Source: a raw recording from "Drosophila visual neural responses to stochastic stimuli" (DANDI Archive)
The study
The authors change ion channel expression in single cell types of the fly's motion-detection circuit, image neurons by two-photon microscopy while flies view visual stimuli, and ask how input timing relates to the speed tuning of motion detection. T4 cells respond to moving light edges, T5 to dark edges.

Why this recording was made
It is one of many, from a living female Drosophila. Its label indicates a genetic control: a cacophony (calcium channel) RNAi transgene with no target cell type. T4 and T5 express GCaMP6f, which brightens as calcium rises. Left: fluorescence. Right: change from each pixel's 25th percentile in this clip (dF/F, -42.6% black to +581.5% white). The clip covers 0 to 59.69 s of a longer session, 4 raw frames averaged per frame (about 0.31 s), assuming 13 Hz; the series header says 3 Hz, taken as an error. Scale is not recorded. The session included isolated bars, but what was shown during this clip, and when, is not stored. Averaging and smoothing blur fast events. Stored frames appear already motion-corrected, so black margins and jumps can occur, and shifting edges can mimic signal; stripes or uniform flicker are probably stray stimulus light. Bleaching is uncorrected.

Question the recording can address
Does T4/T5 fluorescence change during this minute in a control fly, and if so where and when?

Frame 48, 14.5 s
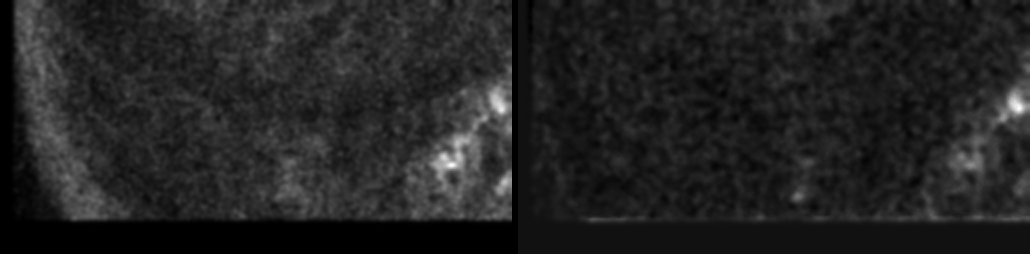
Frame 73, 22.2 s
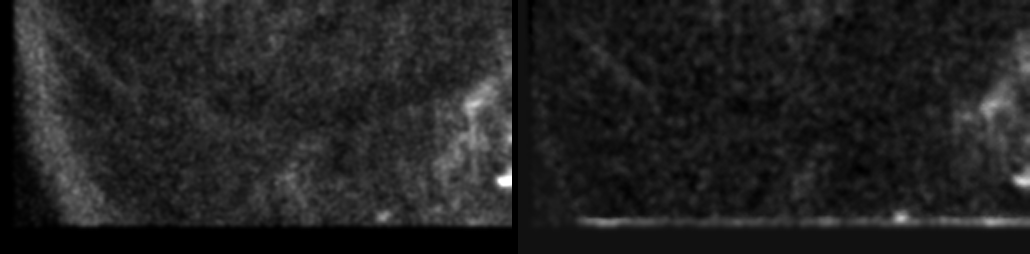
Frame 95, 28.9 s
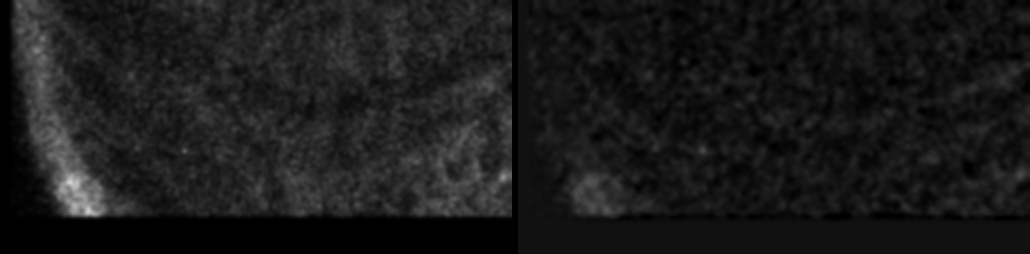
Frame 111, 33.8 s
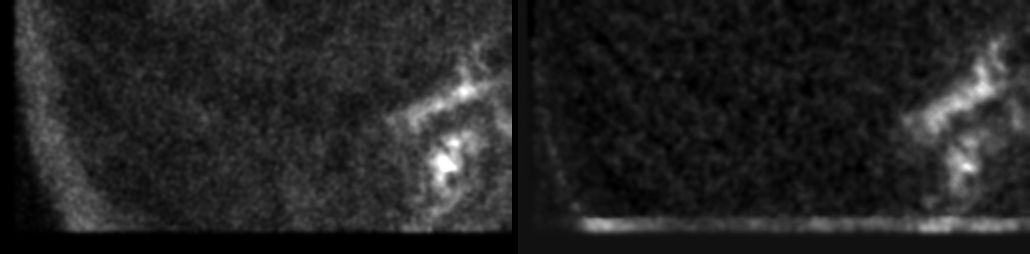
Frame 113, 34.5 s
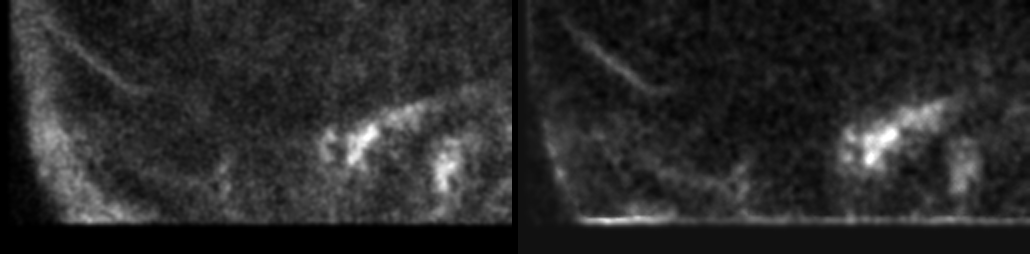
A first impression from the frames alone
The baseline has two states: raised after band-active bouts, at rest after band-silent bouts. Seen in the notes' measurements: the neuropil stays above rest between bouts 1-2 and 3-4, but returns to rest between bouts 2-3 and 4-5. The raised state therefore follows exactly the bouts that recruit the marginal band. Inference: if odd bouts are bright edges that leave the screen bright and even bouts are dark edges that restore darkness, T4 might hold tonic calcium to a bright background. Stray screen light could give the same alternation. Either reading would offer a clue to the missing stimulus record and the band's identity. The slow fall in the first four seconds could be the end of an earlier raised state.

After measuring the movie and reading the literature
Two-state baseline is mostly stray light
The fly's visual brain tissue looks brighter after every other burst of activity, but the empty image corner and the darkest gaps brighten by a similar fixed amount, and dim areas do so at similar times in all six flies opened, so most of the "raised baseline" is probably light leaking from the stimulus screen rather than a lasting calcium signal.

Not run, because the data do not exist here: comparison with logged screen luminance, a screen-off recording, and the source paper's methods. The screen as the source is therefore inferred.

The first reader saw tissue stay bright after bouts 1 and 3 and return to rest after 2 and 4, and asked whether T4 holds calcium under a bright screen or stray light reaches the detector. The pattern is real: the interior median reads 205.6, 251.8, 205.6, 245.1, 205.6, two raised plateaus of two and three rests of three. Two alternations are too few to establish a rule about bout type.

The refuting test named in advance was a step in tissue-free background. It came out positive, though smaller: the far corner reads 17.7, 50.0, 21.2, 50.5, 26.5, a step of 28 against 46 in tissue. It is not a halo of the bright margin: when that margin peaks near 1300 units the corner stays at 39-57, and margin brightness predicts about 1.4 of the 28 units.

In 6 of 6 flies the dimmest areas show the same alternation and the fitted offset is positive, 24-58 units. An area outside labelled tissue was usable in three flies and stepped in all three. Timing is close but not identical: the second rise falls at 33.5-34.5 s in all six, the first fall at 24.3-24.9 s in five, with wider spread at the other transitions and a poor match in rec_15982423. A schedule common to separate animals fits a shared stimulus.

Calcium should scale with the indicator present. The dependence on resting brightness is positive in 2 flies, spans zero in 2 and is negative in 2. In the main fly the gain-like part is about 8% overall, present in the first plateau and absent in the second. So about 18 units of tissue excess remain unexplained there, but no repeatable tissue-wide calcium state is shown. Some local patches stay over 100 units brighter; these are probably real responses.

The falls happen inside even bouts, over seconds, as expected if dark edges sweep a bright screen. The fall over the first four seconds is absent from the corner, so it is not the end of an earlier bright period.

Processing could blur but hardly create this: averaging four frames and smoothing act over about 0.3 s and a pixel, while plateaus last about ten seconds; contrast is fixed within each movie; corner clipping is at most 1.7%. The per-pixel percentile baseline affects only the unused right panel. The clip is one minute of a longer session, so later alternation is unknown.

Nearest opened paper: PMC8371135, on upstream Tm cells. Nothing biological is left as new; baselines here need background subtraction before comparison.

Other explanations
1) Tissue-wide tonic T4/T5 calcium under a bright screen: under 5% as main cause, about 10% as a contributor to the residual. For: slope above zero in 2 of 6 flies; 18 units of excess in the main fly. Against: gain absent in the main fly's second plateau; near zero in 2 and negative in 2 of 6 flies; the excess is similar in a dim gap (16.2) and the median interior (18.1).
2) Halo or out-of-focus GCaMP light in the corner: about 5%. For: the step grows near tissue. Against: in-plane coefficient 0.013, about 1.4 of 28 units. Diffuse light from other depths is not directly tested, but would have to ignore band peaks near 1300.
3) Drift or focus change: under 5%. Drift is real but not two-state, and six flies share the pattern.
4) Bleaching: rejected as the cause; interior rest returns to 205.6 three times.
5) Lingering local responses: real in some patches, not uniform.

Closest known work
Nearest opened: PMC8371135 (passages). Same: GCaMP6f two-photon in the T5 pathway with a DLP blue-light screen; sustained Tm9 OFF responses, calcium decreases to ON, dark backgrounds raising baseline in OFF Tm cells; no significant negative T5 calcium response to ON bars. Different: upstream cells, known stimuli, no T4/T5-wide bright-screen state.
PMC8967382 (passages): L1-L3 plateau calcium follows luminance over 10 s flashes; first-order cells, not T4/T5.
PMC5582866, PMC10673857 (abstracts in search results only): T4/T5 ON/OFF motion; nothing on tonic baseline in the abstracts.
Left as new: nothing biological. Only the dataset-specific note that these six clips carry an additive two-level offset.

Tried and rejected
Row-stripe test: no shared stripes; positive control by injection shows it detects SD 10 units or more. Earlier lower-left window jumped to about 225 at 35.4 s because it took in band edge and motion; replaced by the far corner. First slope fits were biased by regression to the mean; replaced by a split-half baseline. Offset and gain trade off during bouts, so only quiet plateaus were used. Frame-to-frame dark/median correlation of -0.03 to 0.64: ambiguous, dark masks include tissue. Tail of an earlier raised state at 0-4 s: rejected, absent in the corner.

